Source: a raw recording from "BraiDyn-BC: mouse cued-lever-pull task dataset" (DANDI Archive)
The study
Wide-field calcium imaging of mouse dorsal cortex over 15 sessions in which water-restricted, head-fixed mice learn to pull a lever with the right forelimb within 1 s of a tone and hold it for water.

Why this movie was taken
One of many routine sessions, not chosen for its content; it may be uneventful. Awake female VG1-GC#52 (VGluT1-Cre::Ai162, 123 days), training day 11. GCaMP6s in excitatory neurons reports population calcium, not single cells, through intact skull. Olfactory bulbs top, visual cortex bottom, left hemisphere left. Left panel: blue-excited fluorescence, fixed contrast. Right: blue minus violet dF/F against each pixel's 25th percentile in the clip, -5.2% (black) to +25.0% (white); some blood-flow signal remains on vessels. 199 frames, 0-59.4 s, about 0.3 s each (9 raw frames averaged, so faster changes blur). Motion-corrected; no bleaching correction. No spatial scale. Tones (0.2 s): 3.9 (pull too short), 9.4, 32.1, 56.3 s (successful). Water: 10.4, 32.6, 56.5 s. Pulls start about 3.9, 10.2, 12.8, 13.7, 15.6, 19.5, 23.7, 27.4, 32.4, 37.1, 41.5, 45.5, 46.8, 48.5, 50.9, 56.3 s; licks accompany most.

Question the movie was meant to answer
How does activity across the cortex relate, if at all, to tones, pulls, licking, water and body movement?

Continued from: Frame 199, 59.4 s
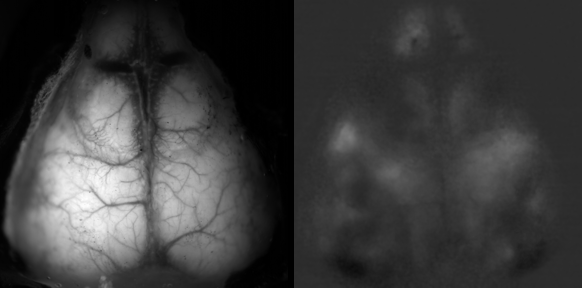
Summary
Dorsal cortex links frontal motor areas, which drive limb and tongue, with somatosensory areas that receive the resulting feedback and with visual and retrosplenial areas. Firing in excitatory neurons raises calcium and brightens GCaMP6s, which fades over roughly a second. Over the minute the cortex cycled between lows and broad, mostly bilateral activity. Limb/trunk somatosensory cortex was active around every pull made with licking, rewarded (12.6, 33.9 s) or not (5.1, 16.2, 20.4, 24.3, 28.2, 38.4 s), with no consistent bias to the side opposite the pulling limb. At 25.5 s frontal, somatosensory and visual cortex fell together; frontal, retrosplenial and visual cortex recovered by 27.0 s, limb/trunk cortex only with the next pull. Visual cortex surged at 31.5 s, before the tone, and stayed high into the rewarded pull. Frontal and lateral somatosensory cortex led at 45.0 and 56.1 s, around the start of a pull. During the last rewarded pull, forelimb and lateral somatosensory activity peaked at 57.9 s and shrank to a small core by 59.4 s, with frontal cortex fading earlier. The olfactory bulbs followed limb/trunk cortex with a lag of about 0.6 s.

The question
The movie answers it partly. Activity relates most clearly to body movement: over 2 s bins the load sensor correlates with limb/trunk and lateral somatosensory calcium (r about 0.8), and less with frontal (0.5) and visual (0.35) calcium. This agrees with other work in which movement correlates are widespread but strongest in primary motor and somatosensory cortex (PMC8324299). All 12 pulls or pull bouts that began with licking were followed by a limb/trunk rise; the three momentary pulls without lick contact (13.7, 45.5, 48.5 s) were not, although two of these came as an earlier response was ending. Similar bilateral patterns follow pulls with and without water. Two rewarded responses (33.9, 57.9 s) were the largest, but the rewarded pulls were also the longest, so water, pulling and licking cannot be separated in three trials. No separate tone response is resolved: frontal activity rose before the 9.4 s tone and began before the 56.3 s tone, and nothing distinct appeared at 32.4 s. Feedback and arousal remain inferred, because the sensor reports movement, not its cause or the body part.

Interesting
1. Visual cortex switches on without a listed event (22.8, 26.4, 31.5 s), and the hemispheres often differ (right stronger at 48.6 s). The load sensor is low at each of these surges, and nearly silent at 31.5 s, so gross movement is unlikely. Arousal, small eye or face movements, or light reaching the eyes could cause them. I am confident of the surges, but not their cause. Pupil and face video, plus recording in darkness, would test this.

2. Lateral frontal cortex falls below half its peak 0.8 to 1.5 s after the last lick contact of every bout, no later than medial limb/trunk cortex and usually earlier (for example 29.4, 34.8, 43.5, 58.8 s). Motor output may end while feedback and calcium decay continue. I am fairly confident of the order, but not of its cause, since area differences in calcium decay or blood flow could mimic it. Aligning many trials to movement offset, with full blood-flow correction, would test it.

3. The olfactory bulbs look independent of cortex in single frames, raised during the cortical low at 25.5 s and low during the frontal events at 45.0 and 56.1 s, but they mostly repeat limb/trunk activity about 0.6 s later (r about 0.8). Sniffing that accompanies and outlasts movement may drive them; in other work, mitral and tufted cell activity in awake mice could be predicted from sniff timing (PMC3610170). I am confident of the lag, but not of sniffing. Recording respiration and an activity-independent fluorophore would test neural versus vascular origin.

